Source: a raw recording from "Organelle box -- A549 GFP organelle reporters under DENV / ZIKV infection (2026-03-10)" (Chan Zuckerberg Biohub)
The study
Live A549 human lung adenocarcinoma cells, each well carrying one GFP-tagged organelle marker, were imaged in 3D every 6 h on a spinning-disk confocal, in two uninfected wells, one Dengue virus well and one Zika virus well.

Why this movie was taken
It is one field of many in a collection made to compare organelle reporters with and without infection; it was not chosen for what it shows. This is Zika well D1, one of 16 Zika fields with this marker. Left: GFP-tagged NPM1, a nucleolus marker, as a maximum projection that may not span the cells' whole depth (gamma 0.7, fixed contrast; the brightest parts can saturate). Right: label-free phase, one plane, reconstructed from brightfield. Scale 0.353 µm per pixel. Only 4 frames, at 0, 6, 12 and 18 h after the first; filming began a few hours after virus was added, exact delay and dose not given. No channel reports which cells are infected. Cells can move, divide or detach unseen between frames. Bleaching, drift and focus are uncorrected. Fields of one well may overlap and are not independent replicates.

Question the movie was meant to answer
Do NPM1-GFP distribution and brightness, nuclear shape, and cell shape or number change over 18 h in the Zika virus well, and does any change differ from the uninfected wells?

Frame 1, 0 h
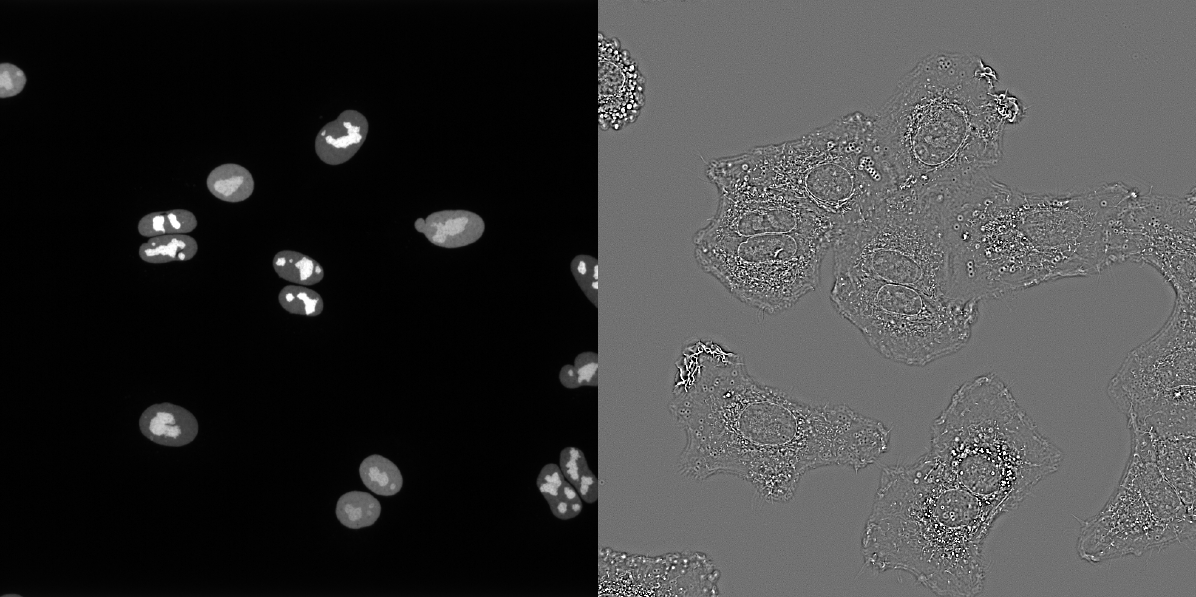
The nucleolus is where these A549 cells transcribe ribosomal RNA and assemble ribosomal subunits. NPM1 concentrates in its outer granular component, binding rRNA and ribosomal proteins in a condensate that, in other work, exchanges continually with the nucleoplasm. NPM1-GFP therefore reports both nucleolar shape and how much protein is held there. Zika replicates on ER membranes in the cytoplasm, but flavivirus capsid protein can enter nucleoli in other systems, so the experiment asks whether infection disturbs this compartment or the cell around it.

At this point the cells retain organized nucleoli: NPM1 fills one to several irregular, lobed bodies per nucleus, with little visible in the cytoplasm. Partitioning varies, however. Some nuclei have intense nucleoli over a dim nucleoplasm, whereas others have weaker nucleoli and a relatively brighter nucleoplasm. Closely paired nuclei match each other, suggesting recent sisters or binucleate cells; phase does not clearly show a boundary between every pair. Reporter expression, cell state or early stress could explain the differences, and infection cannot be assigned.

Most cells are flat and spread, with granular perinuclear cytoplasm. At least two nuclei carry a small bud, and one cell at the field's edge is rounded and granular, so some abnormality is already present at the start.

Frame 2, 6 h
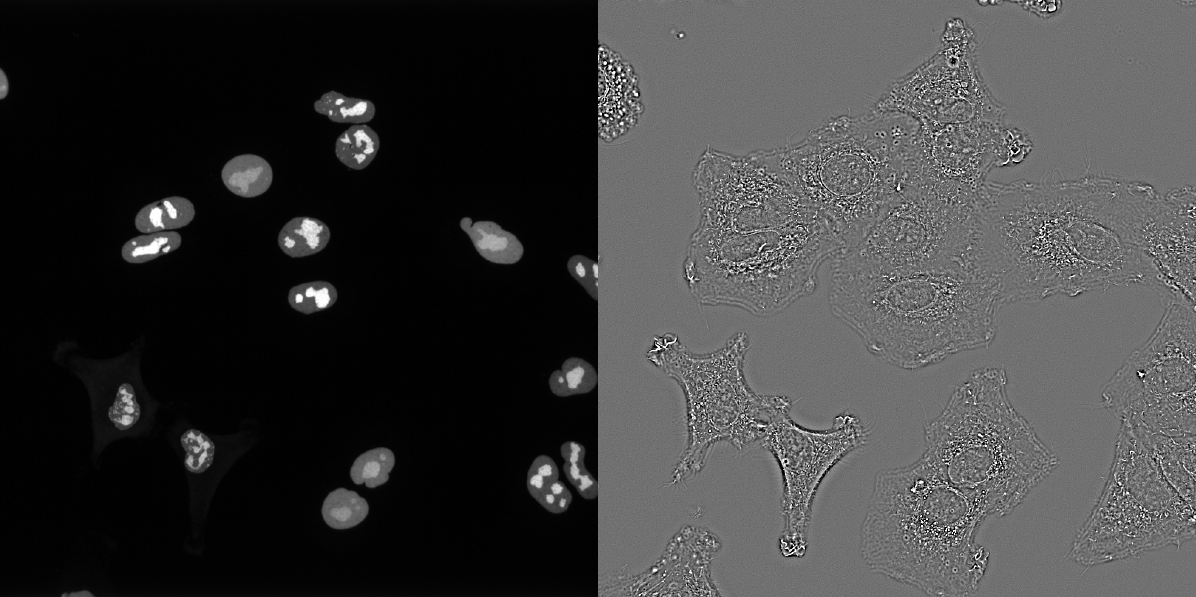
Cell division continues in this Zika well. One spread cell below the main cluster has been replaced by two small, angular cells, which are probably daughters still in early G1; their nuclei hold about equal NPM1, each roughly half of what the earlier nucleus held. Their nuclei hold NPM1 in many patches, and faint NPM1 remains in their cytoplasm. In other cells, NPM1 disperses at mitosis, then returns to the nucleus as nucleoli rebuild and fuse, so this is better explained by mitotic exit than by viral disruption. At the top of the cluster, two nuclei where there was one suggest another, perhaps earlier, division; one is lobed, possibly from a segregation error.

The central paired nuclei have separated, from about 12 to 21 µm between centres, favouring sister cells, while the left pair stays together and could be binucleate.

Weak partitioning is mostly a stable trait here. Three of the four weakly partitioned nuclei fully in view keep the contrast they had, with nucleoli 1.6 to 1.9 times as bright as the nucleoplasm. Only the one in the upper cluster has lost contrast, from about 2.1 to 1.7 times, while its nucleus spread from about 180 to 214 µm². NPM1 leaving the nucleolus is one sign of nucleolar stress, and Zika lowered nucleolar NPM1 in infected rat neural progenitors (PMC5709411), but one enlarging nucleus could equally be growing toward division. Uninfected wells also contain weakly partitioned nuclei, so the trait alone does not mark infection.

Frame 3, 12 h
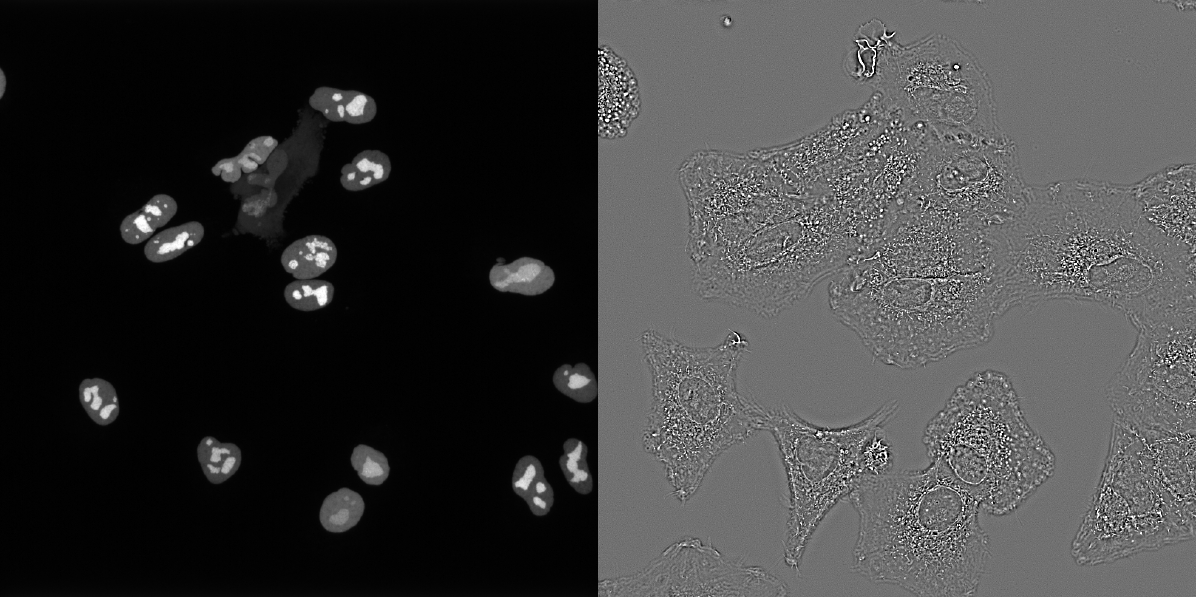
The weakly partitioned cell in the upper cluster has probably divided, with both resulting nuclei misshapen. Its smooth, round nucleus is gone; in its place lie one brighter, multilobed nucleus and a dimmer group of nuclear fragments whose NPM1 also fills an elongated cytoplasm. That cytoplasmic pool stops sharply at the bright nucleus, beyond which the signal drops to background, so the two nuclei probably sit in separate daughter cells. Missegregated chromosomes could produce such shapes in both. Only one daughter fails to hold NPM1 in its nucleus, either because import is late after mitosis or because its envelope ruptured afterwards; cancer cells can rupture transiently in interphase (PMC12715200). Mitosis was not captured, and uninfected wells also contain lobed nuclei with NPM1 in the cytoplasm, so nothing here ties this to Zika.

The lower daughters, by contrast, have recovered: both have spread, their cytoplasmic NPM1 has cleared, and its many patches have become a few larger nucleoli, supporting normal mitotic exit.

The central nuclei are touching again, but phase shows a boundary between their cells. The upper one's nucleoli have become more fragmented and granular while its neighbour's stay compact, so the change is cell-specific. The right-hand cell's nuclear bud is now a small, dim body, possibly a micronucleus, and granular cytoplasm crowds a dented side of its nucleus. The other weakly partitioned nuclei show no loss of nucleolar contrast.

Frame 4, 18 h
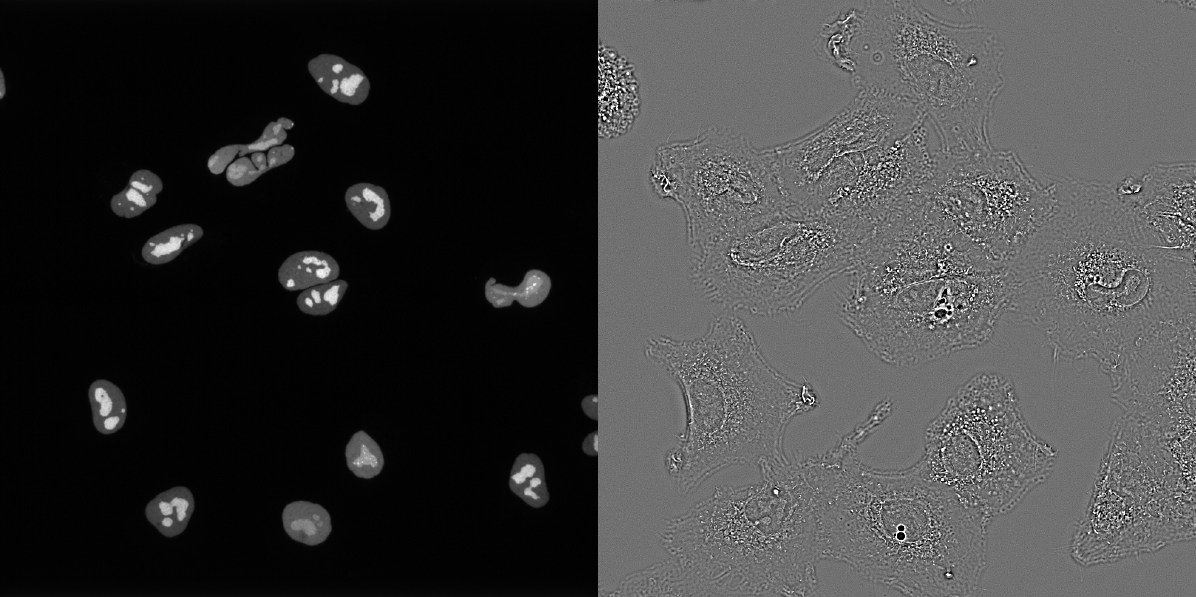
The upper daughter that had NPM1 in its cytoplasm has regained nuclear NPM1. Its cytoplasmic pool has cleared and its fragments have brightened to match the adjacent lobed nucleus; the two now hold similar amounts of NPM1, as sisters would, although both remain misshapen. Delayed import or envelope repair would both do this. In an uninfected well, a cell with a lobed nucleus also showed cytoplasmic NPM1 at one time point and had cleared it by the next, so leak and recovery need no virus.

The right-hand nucleus has become two unequal lobes, about 127 and 77 µm², joined by a waist of about 4.6 µm through which a strand of NPM1 passes, and it curves around granular cytoplasm. In other work, Zika gathers ER into a perinuclear replication compartment (PMC10754076), which could press on a nucleus; that is possible here, but this nucleus was already budded. NPM1 now forms bright specks in its larger lobe, and in the nucleolus of a weakly partitioned lower cell, suggesting nucleolar reorganization or stress.

Elsewhere nucleoli are intact. The upper central nucleus's granular bodies have smoothed into a curved band with a few small bodies, so that change was at least partly reversible, and the lower daughters' have consolidated further. The left pair's nuclei have moved from about 12 to 21 µm apart, each with its own granular cytoplasm, which favours two cells although phase resolves no boundary between them. The brightest nucleoli have dimmed by about 15% since 12 h. Uninfected fields also dim over the series, so this is not evidence of nucleolar loss. There is no widespread cell loss.

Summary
NPM1 condenses with rRNA and ribosomal proteins in the nucleolus's granular component, so its distribution reports nucleolar organization. At 0 h most A549 cells were flat and held NPM1 in lobed nucleoli, but several had weak nucleolar contrast and at least two nuclei were budded. By 6 h one lower cell had divided. Its daughters held NPM1 in many patches with a faint cytoplasmic pool, then spread, cleared that pool and consolidated their nucleoli by 12–18 h, as expected after mitotic exit. A second, upper cell had probably divided too.

By 12 h a weakly partitioned cell had probably divided into two cells, both with misshapen nuclei; NPM1 filled the cytoplasm of only one. By 18 h that pool had cleared and the two nuclei held similar NPM1, so nuclear retention recovered although nuclear shape did not. The right-hand budded nucleus became a two-lobed form with a narrow waist and NPM1 specks. Most other cells kept intact nucleoli and stayed attached.

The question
This movie answers partly. Within the field, NPM1 distribution changed in individual cells: patches and cytoplasmic signal after division (6 h), leakage or delayed import in one cell (12 h), granular nucleoli in one nucleus (12 h) and specks in two (18 h). One weak nucleus lost contrast by 6 h; the others did not. The brightest nucleoli dimmed by roughly a quarter over 18 h, with saturation hiding some of it, while some nuclei at the field's edge did not. Nuclear shape worsened markedly in three nuclei from two starting cells (12–18 h). Division added cells without widespread loss.

Four uninfected fields and one more field of this Zika well allow a limited comparison. The uninfected fields also show weak partitioning, dimming (nucleoplasm down about 3–21%, against 12% here), lobed nuclei and cytoplasmic NPM1 that clears, so none of these is specific to Zika. Nuclei in view rose from 14 to 16 here and 19 to 21 in the other Zika field, against 13–14 rising to 17–28 in uninfected fields; slower growth is possible, but cells cross the edges. Nuclear deformation and granular NPM1 are the best candidates for a Zika difference. With few fields from one Zika well, and infected cells unmarked, an effect of infection is not established.

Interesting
1. Deformed nuclei and granular NPM1 increased in the neighbouring Zika field too. There, strongly indented nuclei went from 1 of 17 to 6 of 18 over 18 h, against 5 of 42 to 3 of 69 in the four uninfected fields. Coarse NPM1 granularity at 18 h appeared in both Zika fields and in none of the uninfected ones, apart from borderline values there at earlier times. Zika disrupts nucleoli in neural progenitors and neurons (PMC5709411), but whether it does so in A549 cells is a guess here. Confidence is low to moderate. Scoring all fields, then staining for Zika envelope or NS protein and Pol I activity, would test it.

2. At 12 h NPM1 filled the cytoplasm around the dim fragments and stopped sharply at the adjacent lobed nucleus, which had kept its signal. Sisters leaving one mitosis should import together, so this favours rupture and repair in one daughter, although late import is not excluded. An uninfected cell with a lobed nucleus showed a similar pool that cleared within 6 h. Confidence is moderate that retention failed and recovered, low about the cause. Imaging every few minutes with DNA, an import reporter and cGAS or BAF would separate the options.

3. The worst deformations in this movie arose in cells with weak NPM1 contrast, but weak contrast does not predict deformation well: weakly partitioned nuclei stayed round in the lower cell pair and in uninfected fields, and high-contrast nuclei deformed in the other Zika field. Different reporter expression or DNA content may explain the weak class. Confidence is low. Following initial contrast against later shape in every field, with a DNA stain, would test it.

